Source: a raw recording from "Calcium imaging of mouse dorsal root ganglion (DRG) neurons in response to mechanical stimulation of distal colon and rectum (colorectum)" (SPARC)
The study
The authors remove the mouse colorectum with its spinal nerves and DRGs (T12 to S1), keep them in warm Krebs solution, and stimulate the colorectum mechanically and then chemically, to characterise the sensory neurons that serve it and map their positions across ganglia.

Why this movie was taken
It is one recording of many, not chosen for what it shows and possibly uneventful. It films the L2 DRG of mouse 20200930 (saline group), still connected to the colorectum. VGLUT2 sensory neurons express GCaMP6f (brighter when calcium rises). The stimulus, read from the file name, is graded colorectal distension (15 to 60 mmHg); onset times are not recorded. Only a small share of the neurons serve the colon. Left: widefield fluorescence, reduced in size. Right: the same field, aligned, showing each spot's rise over baseline relative to its surroundings (black none, white 6%), lightly smoothed; it hides field-wide changes, and movement, focus shifts or debris can light it up. Rings or crescents there are probably dust. 175 frames, one kept in 7, so brief events can be missed. No time stamps (complete recordings last about 30 to 35 s); scale not recorded.

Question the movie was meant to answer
Do any neurons in this ganglion change their calcium signal during colorectal distension, and if so which and when?

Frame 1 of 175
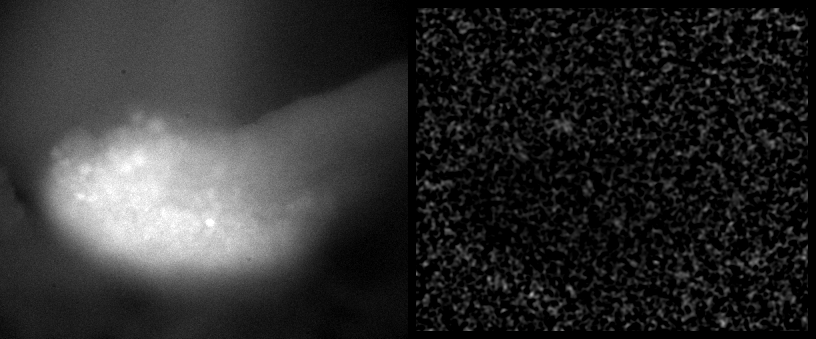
The L2 dorsal root ganglion holds the cell bodies of sensory neurons whose axons split, one branch running out to the body, here including the colorectum, and the other toward the spinal cord. Stretch of the gut wall opens mechanically gated channels in the colonic endings, and if the endings reach threshold, action potentials travel to the ganglion. Spikes that invade a soma open its voltage-gated calcium channels, and GCaMP6f brightens within a fraction of a second, then dims as calcium is cleared, over 1 to 2 s in mouse DRG somata (PMC6513768). Graded distension from 15 to 60 mmHg should therefore recruit low-threshold afferents first and high-threshold, probably nociceptive, ones later. Since few neurons here serve the colon, a true response would probably be one or a few isolated somata.

At this moment the ganglion appears to be at rest. Its neurons glow with baseline GCaMP6f as a dense, blurred mass that narrows into a dimmer nerve or root, with individual somata resolved mainly along one margin and one especially bright cell deeper in the body. That brightness alone could mean high expression, raised resting calcium or an unhealthy cell, not firing. The rise-over-baseline map is mostly fine noise, with only faint excesses over the very bright cell and the upper-margin somata that this noisy first frame cannot establish as responses.

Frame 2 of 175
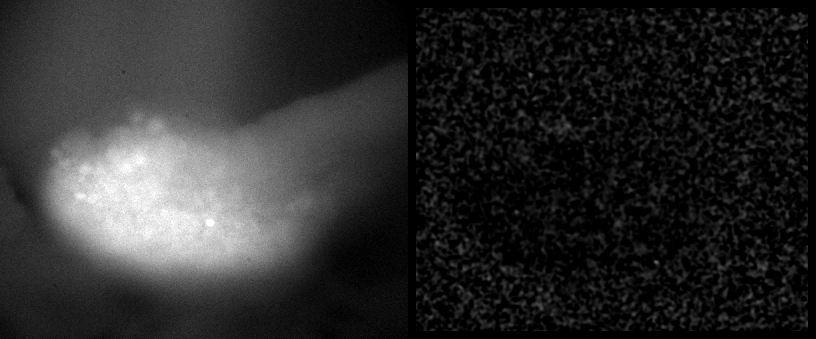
The ganglion stays at rest over this short step. No soma shows a new rise in calcium, and the rise-over-baseline map holds mainly fine noise, weaker than before. The one pinpoint that stands out, low in the ganglion, is much smaller than a soma and coincides with a small dark speck in the raw image, so it is probably dust rather than a firing neuron.

The very bright cell deeper in the ganglion carries a faint excess in the map that does not change between the two frames. This looks like a slow or steady state rather than a fresh burst of spikes, although the raw image saturates on this cell and cannot show small changes in it. Either distension has not begun, or the pressure is still below threshold for any L2 afferent visible here. A few spikes in a deep, blurred soma could also go undetected, so this silence does not show that colonic neurons are absent.

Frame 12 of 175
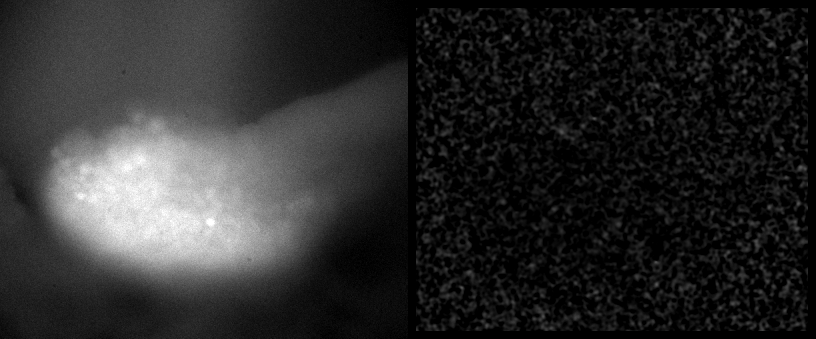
The ganglion's neurons stay quiet over these roughly two seconds, with no soma producing the clear rise and slower decay that a burst of spikes would give. Two faint features lie on real cells. A weak patch over the small somata along the upper margin persists without growing, and the very bright deep cell keeps a slight excess that has declined only a little. Calcium clearing slowly after earlier activity could do this, but so could bleaching or a small shift in focus, and neither feature counts as a distension response.

In the last few frames the ganglion itself begins to creep toward its upper margin, by a small amount and relative to the fixed dark specks. A colon starting to fill could tug on the ganglion through the attached nerves, but bath flow or drift would look the same. If this is the first pressure step, the afferents visible here are still below threshold.

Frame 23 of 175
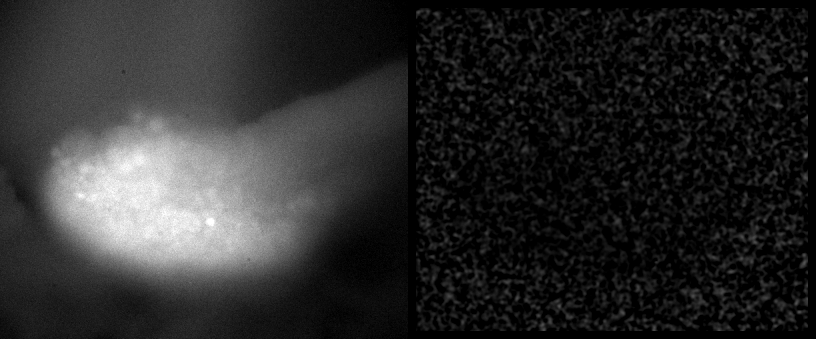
One small cell in the crowded body may be sparsely active, while the rest of the ganglion stays at rest for roughly another two seconds. A compact spot rises just above the noise early in the interval, around frames 13 and 14, on a small bright body in the raw image, and a weaker rise recurs there near frame 20. A few spikes could do this, but the signal is too close to the noise to decide. The strongest flicker elsewhere lies over dim tissue, where few photons make fractional noise larger, so it does not report activity in fibres.

The patch over the upper-margin somata and the excess on the very bright deep cell fade slowly and show no transient, which suits a slow change in state or imaging better than firing. The ganglion finishes its small creep toward the upper margin and then holds there. A held displacement would suit steady tension from a distended colon, although drift that has settled is equally possible. No resolved soma has been recruited.

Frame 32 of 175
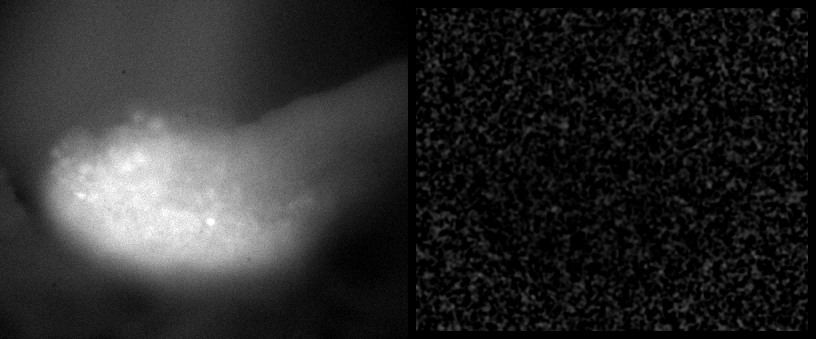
The small cell in the crowded body now becomes active in a more sustained way. Its GCaMP6f signal rises from about frame 26 and stays above the noise, fluctuating, through frame 32, just over a second. The signal is compact, lies on the small bright body where the weaker rises appeared before, and lifts that body by about 2 to 3% relative to its surroundings. In a similar preparation a single action potential usually gave a rise of more than 3% that cleared in 1 to 2 s (PMC6513768), so repeated sparse spikes, diluted by the glow of neighbours, could produce this.

The ganglion stays held in its slightly displaced position throughout, and no jump in position accompanies the rise, so movement is an unlikely cause. The upper-margin somata produce no transient, and the very bright deep cell keeps its slowly fading excess. If the colon is being gently stretched, this could be a low-threshold afferent, but spontaneous firing would look the same.

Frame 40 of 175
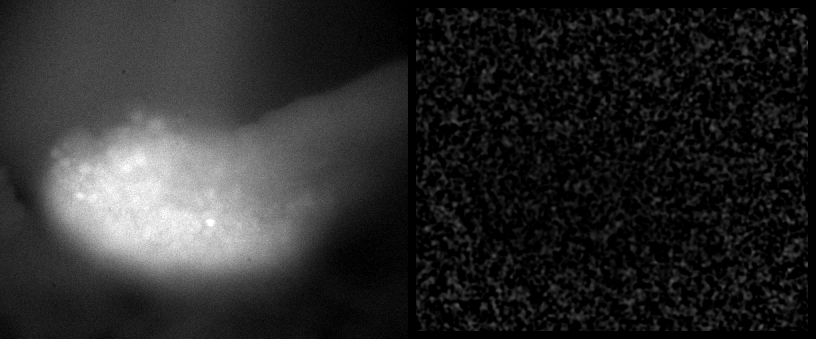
The small cell in the crowded body remains active for roughly another second and a half. Its calcium signal peaks again around frame 33 and then eases slowly, still visible at frame 40, so spikes probably continue at a low rate. No other soma joins it. The very weak excesses along the blunt end and beside the very bright deep cell do not fill somata and are better read as noise or slight movement.

The ganglion itself slips part of the way back toward its earlier position at frame 34, after being held for about 24 frames, or 4 to 5 s. Earlier work on a similar preparation stepped the pressure through 15, 30, 45 and 60 mmHg for 5 s each (PMC6513768), so a pull and release of this length could mark the first step acting through the attached nerves, though one such movement could still be drift. If that is right, the small cell kept firing after release as well as during the step, which is not what stretch alone would drive.

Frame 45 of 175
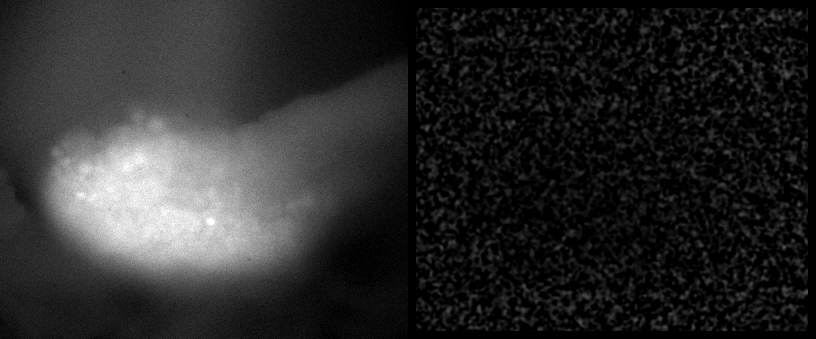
The small cell in the crowded body falls silent over about a second. Its calcium signal, already fading at frame 40, sinks into the noise by about 43, as expected when spikes stop and calcium is cleared. No other soma gains calcium signal.

Meanwhile the ganglion is pulled toward its upper margin a second time at frame 42, abruptly and farther than before, while the dust specks stay put. A repeated pull after a short pause fits a series of pressure steps better than drift, so the second step, 30 mmHg, has probably begun. The cell's decline had started before this pull, so the movement did not simply carry it out of view, but any last activity at that moment is harder to judge. The very bright deep cell's faint excess also drops as the ganglion moves, which suits a small change of position or focus as well as falling calcium. No visible soma has yet answered the new pull with a calcium rise.

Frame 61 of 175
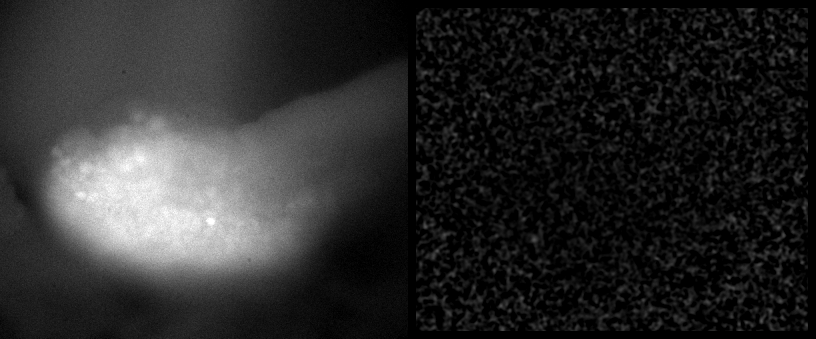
The ganglion's neurons are silent for about another three seconds while the ganglion stays held in its second displaced position. If this is the 30 mmHg step, pressure is already in the range considered noxious for mouse colorectum, above 20 mmHg (PMC6513768), yet no soma shows a calcium rise that can be followed across frames. High-threshold afferents would be expected to begin firing here, so the visible cells probably include few of them, or they fire too little to detect.

The small cell that was active earlier stays silent, so its firing does not increase with the presumed pressure. In the final frame a faint spot rises just above the noise in the lower part of the crowded body, elsewhere from that cell. The ganglion does not move at this moment, so a shift did not cause it, but one frame cannot separate the start of a calcium rise from noise. Spikes continuing in that cell should make the spot grow or persist.

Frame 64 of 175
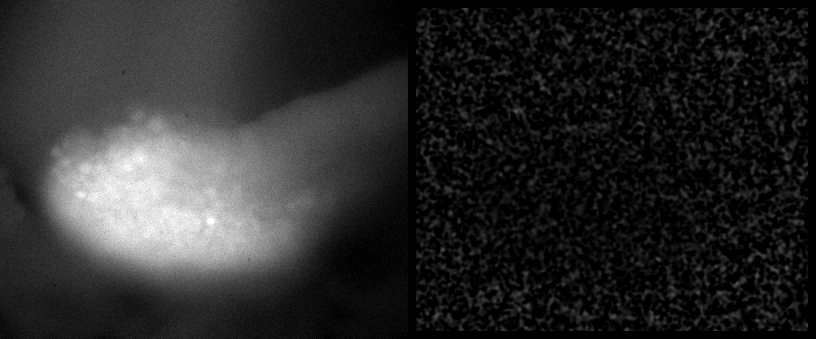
The ganglion's neurons remain at rest over this short interval of about half a second. The faint spot in the lower part of the crowded body, which I left open as a possible first moment of a calcium rise, sinks back into the noise within a frame or two and does not return. A soma that kept firing would have held or built its GCaMP6f signal across these frames, so noise is now the better reading, although one or two spikes in a blurred cell cannot be excluded.

A different small spot held its place for two frames and then faded, but it sits in the dark area just outside the nerve or root, where no neuron is visible. It is probably drifting debris or noise rather than calcium in a cell. The ganglion is still held in its displaced position, and neither the upper-margin somata, the very bright deep cell nor the small cell that fired earlier shows a rise, so no afferent recruited by the presumed pressure is detectable yet.

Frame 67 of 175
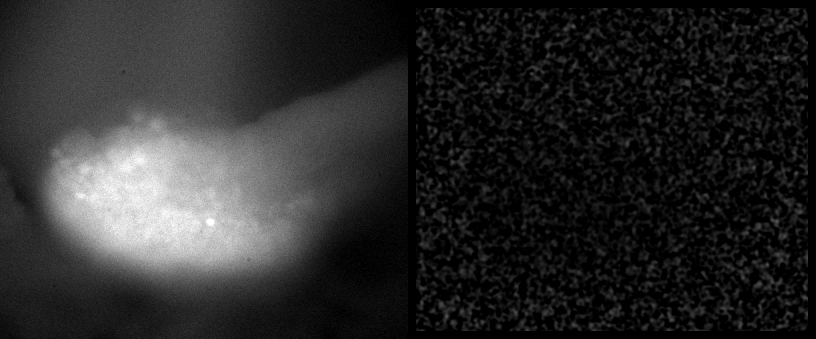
The ganglion is released from its second displacement at frame 66 and moves back from its upper margin. It had been held for about 24 frames, or 4 to 5 s, as in the first episode, so the second pressure step has probably just ended. Equal holds separated by a short pause are hard to explain by bath flow or drift, and point to the colon pulling on the ganglion through its nerves.

The neurons do not answer the release. No soma gains calcium signal that carries from one frame to the next, and the flicker is strongest over the dim nerve or root and changes pattern in every frame, so it does not report calcium rising in axons. The map is quietest over the bright cell mass, where more photons make fractional noise smaller, so a sustained rise in a soma near the surface should stand out there. The visible cells therefore were probably not strongly driven by this step, though glow from neighbours could mask a weak response in a deep one.

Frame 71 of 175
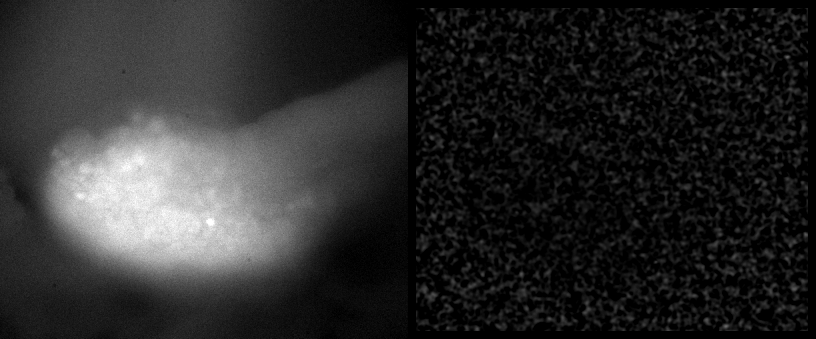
The ganglion's neurons remain at rest for a little under another second, in the pause after its second displacement. The ganglion keeps the position it returned to, and no soma gains calcium signal that carries across frames. The map holds only fine flicker that rearranges each time, still weakest over the bright cell mass. No upper-margin soma gives a transient, and the very bright deep cell adds no rise to the weak residue of its early excess. The small cell that was active earlier also stays silent, so it is not firing steadily between the presumed pressure steps.

About 40% of the way through, the movement of the ganglion gives the best indication that the colon has been stretched, while the calcium of its neurons gives none. An afferent that fires when the wall relaxes should have responded around now, and none is visible. The colonic afferents among these cells may be few, below threshold at the pressures reached so far, or firing too little to detect.

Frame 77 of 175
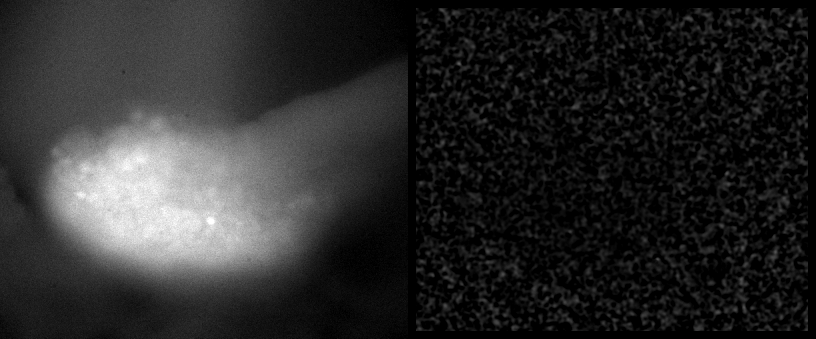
The ganglion is pulled toward its upper margin for a third time, abruptly at frame 75 and farther than in either earlier episode, while the dust specks stay in place. Pulls that start at regular intervals and grow each time fit a distension protocol that raises the pressure in steps, so this is probably the 45 mmHg step acting through the attached nerves.

The neurons have not responded by the end of this interval, about half a second into the pull. No soma gains calcium signal that carries from one frame to the next. One slightly stronger fleck lasts a single frame in the dark area beyond the somata, so it does not report a firing neuron. The upper-margin somata, the very bright deep cell and the small cell active earlier hold steady. GCaMP6f would show a strong burst within a few frames, so brisk firing at the onset of the stretch is unlikely in well-resolved cells, although sparse or delayed firing could follow.

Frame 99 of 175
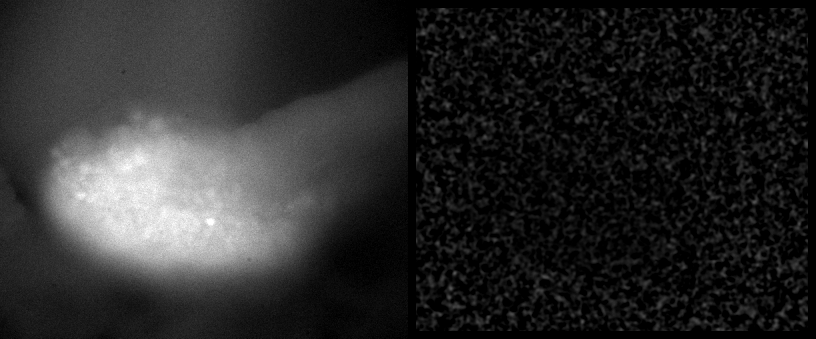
The ganglion's neurons stay silent for about four seconds while the ganglion is held in its third and so far largest displacement, which ends abruptly at frame 99. The hold again lasts about 24 frames, or 4 to 5 s, so it probably spans the 45 mmHg step. No soma shows a calcium rise that builds or outlasts the flicker. Both low- and high-threshold muscular afferents fire at this pressure in similar preparations (PMC6513768), so the resolved cells probably include few or none, unless they fire too weakly to detect.

A faint patch near the lower edge, where the cell mass gives way to dimmer tissue, appears around frames 80 to 82 but is gone by 84, so it is better read as noise. The tiny fleck low in the ganglion recurs weakly on its dark speck, as expected when tissue moves against fixed dust. The small cell active earlier stays silent throughout, so its firing does not follow the presumed pressure. Weak responses in deep cells could still be hidden.

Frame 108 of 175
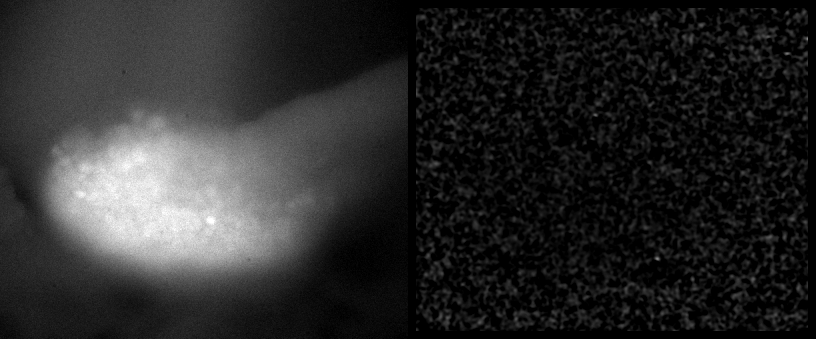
The ganglion is pulled toward its upper margin a fourth time, abruptly at frame 107 and much farther than before, after a pause in which its neurons stayed at rest. The very bright deep cell and its neighbours move together while the dark specks stay put. The speck low in the ganglion lights up in the map at 107 and more strongly at 108, with a fainter fleck at another speck just beyond the upper margin. Because the map is aligned to the tissue, fixed dust slides across it, so these flecks report movement rather than calcium.

Four pulls of rising size at regular intervals match the four pressure steps expected here, so this is probably the onset of 60 mmHg, strongly noxious for mouse colorectum. The pull does not record pressure directly, but flow or drift would hardly repeat so regularly. No soma has gained calcium signal in the first two frames. Recruited afferents should brighten as whole somata and stay bright over the coming frames.

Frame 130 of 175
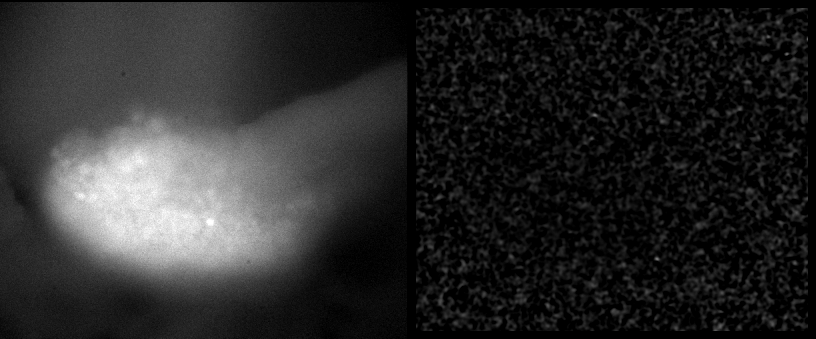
The ganglion is held in its fourth and largest displacement for about four seconds, and its neurons still show no recruitment. The whole-soma brightening that I said would follow has not appeared, so if this is the 60 mmHg step, no well-resolved cell fires in a sustained way at strongly noxious pressure. The upper-margin somata, the very bright deep cell and the small cell active earlier give no lasting signal.

The pinpoint fleck on the dark speck low in the ganglion lasts through most of the hold, with fainter ones just beyond the upper margin. They neither spread to soma size nor follow a rise and decay, so they report dust lying out of register with displaced tissue. The whole image jumps back and forth in this stretch, cells and specks together, but the tissue stays displaced relative to the dust throughout, so the pull itself is sustained. These jumps make brief, weak responses harder to exclude, and high-threshold or sparsely firing afferents could still be undetected.

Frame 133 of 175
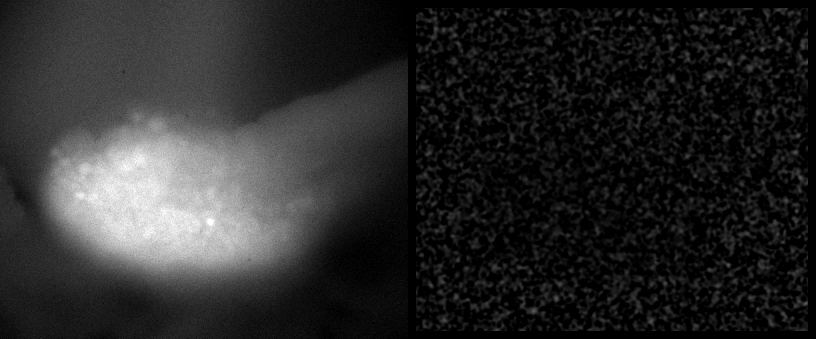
The ganglion is released from its largest displacement at about frame 131 and is back near its earlier position by 133, so the fourth pressure step has probably just ended after about 24 frames, or 4 to 5 s. The pinpoint fleck on the dark speck low in the ganglion, and the fainter ones beyond the upper margin, sink into the noise as tissue and dust come back into register. Calcium clearing from a cell is unlikely, because none of them ever filled a soma.

The neurons show no answer to the release, as no soma gains calcium signal that carries across these frames. The upper-margin somata and the very bright deep cell stay steady, so the strongest pull came and went without detectable firing in well-resolved neurons. A sudden fall in wall tension could still excite or disinhibit an afferent a little later, and sparse spiking in deeper cells remains possible.

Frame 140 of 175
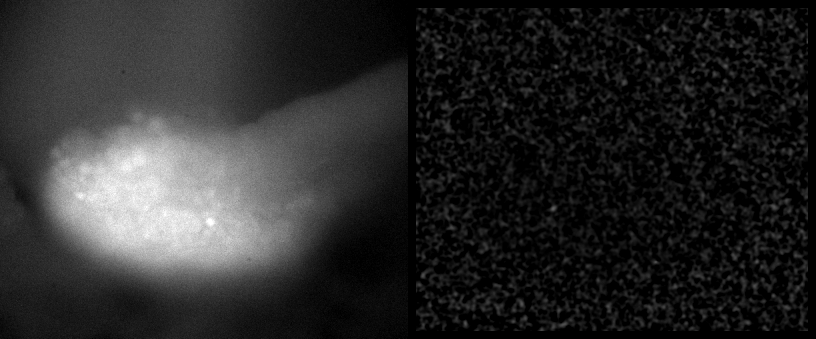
The small cell in the crowded body, active in the first quarter of the recording, fires again. Its GCaMP6f signal jumps clearly above the noise in the final frame, at the same place and on the same small bright body, after a long silence through the last three displacements of the ganglion. The ganglion has been still since its release and does not move at this frame, so neither a shift nor dust explains the rise, and return to the same body makes chance noise very unlikely.

The rise comes about one and a half seconds after the presumed end of the strongest pressure step. It could be an after-discharge, or the return of firing that stretch had suppressed, but a spontaneously active cell could also fire at this moment by coincidence. The cell is compact, so it is probably a small neuron or the visible part of a deeper one. No other soma joins it, so there is no wider recruitment of afferents.

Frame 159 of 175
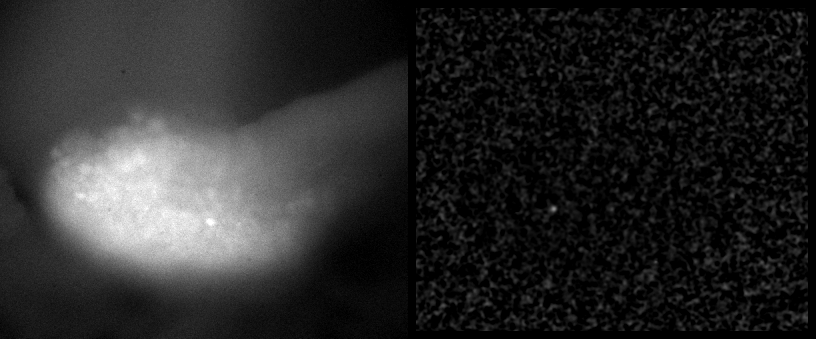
The small cell in the crowded body fires intermittently, with one calcium transient ending and another starting within about four seconds. The rise that began at 140 peaks near 141, holds to about 143 and is lost in the noise by 146, roughly a second in all. After a pause with at most a weak rise near 154, the signal climbs again from 157 and is stronger still at 159. A fast rise with clearance over about a second is what GCaMP6f shows after a brief burst of spikes in a DRG soma.

The signal coincides with a small bright body in the raw image, which brightens by about 2 to 4% relative to its surroundings, and the ganglion stays still throughout, so dust or a focus shift is unlikely. The presumed pressure steps are over, so this firing is not driven by held stretch. It is probably spontaneous, or an after-effect of the distension. The upper-margin somata and the very bright deep cell show no such transients.

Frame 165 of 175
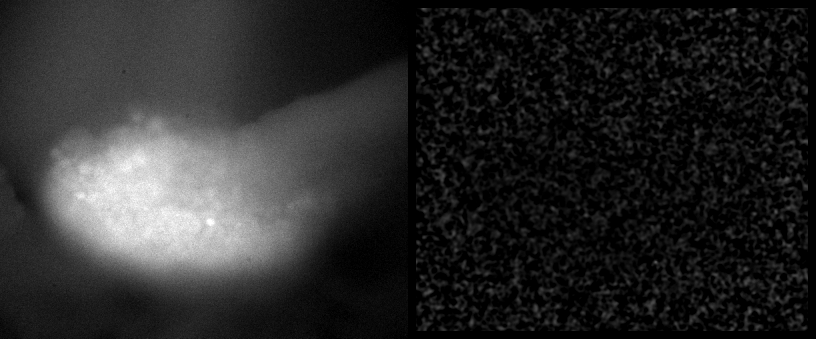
The small cell in the crowded body reaches its strongest calcium signal of the movie, at about frame 160, and then clears it. The signal is still clear at 163, weak at 164 and close to the noise at 165, so the whole transient, counted from its start at 157, lasts about one and a half seconds. This rise and smooth decay is the shape expected of GCaMP6f after a brief burst of spikes, and the underlying body brightens by about 4% over its surroundings, as large as the response reported for one or a few action potentials (PMC6513768).

The signal stays within a small body, so this is probably a small neuron, or one partly hidden among its neighbours. The fleck on the low dark speck flickers on its own schedule, so no shared tissue shift explains both. With the ganglion still and the presumed distension over, the cell is more likely spontaneously active than stretch-driven, and no other soma fires with it.

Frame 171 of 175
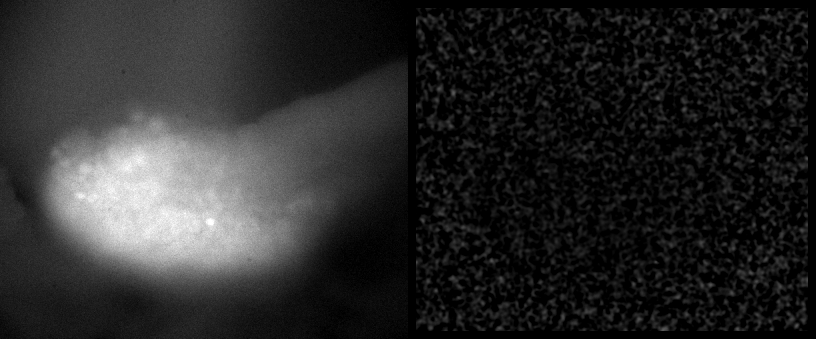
The ganglion's neurons are at rest for just over another second. The small, intermittently firing cell in the crowded body settles back into the noise, so its last burst ended with calcium cleared and no new spikes strong enough to detect. Its signal appeared early in the recording, was absent through the last three presumed pressure steps, and returned twice after them. A slowly adapting colonic afferent should instead fire during held stretch and more strongly at higher pressure, so this cell is better read as spontaneously active than as a distension responder.

The pinpoint fleck low in the ganglion keeps flickering on its dark speck without filling a soma, which again suits dust rather than calcium. The ganglion has not moved since its last release, the upper-margin somata give no transient, and the very bright deep cell holds steady. With under a second left, no well-resolved neuron has shown a response to stretch, although afferents in deep or blurred cells could have fired undetected.

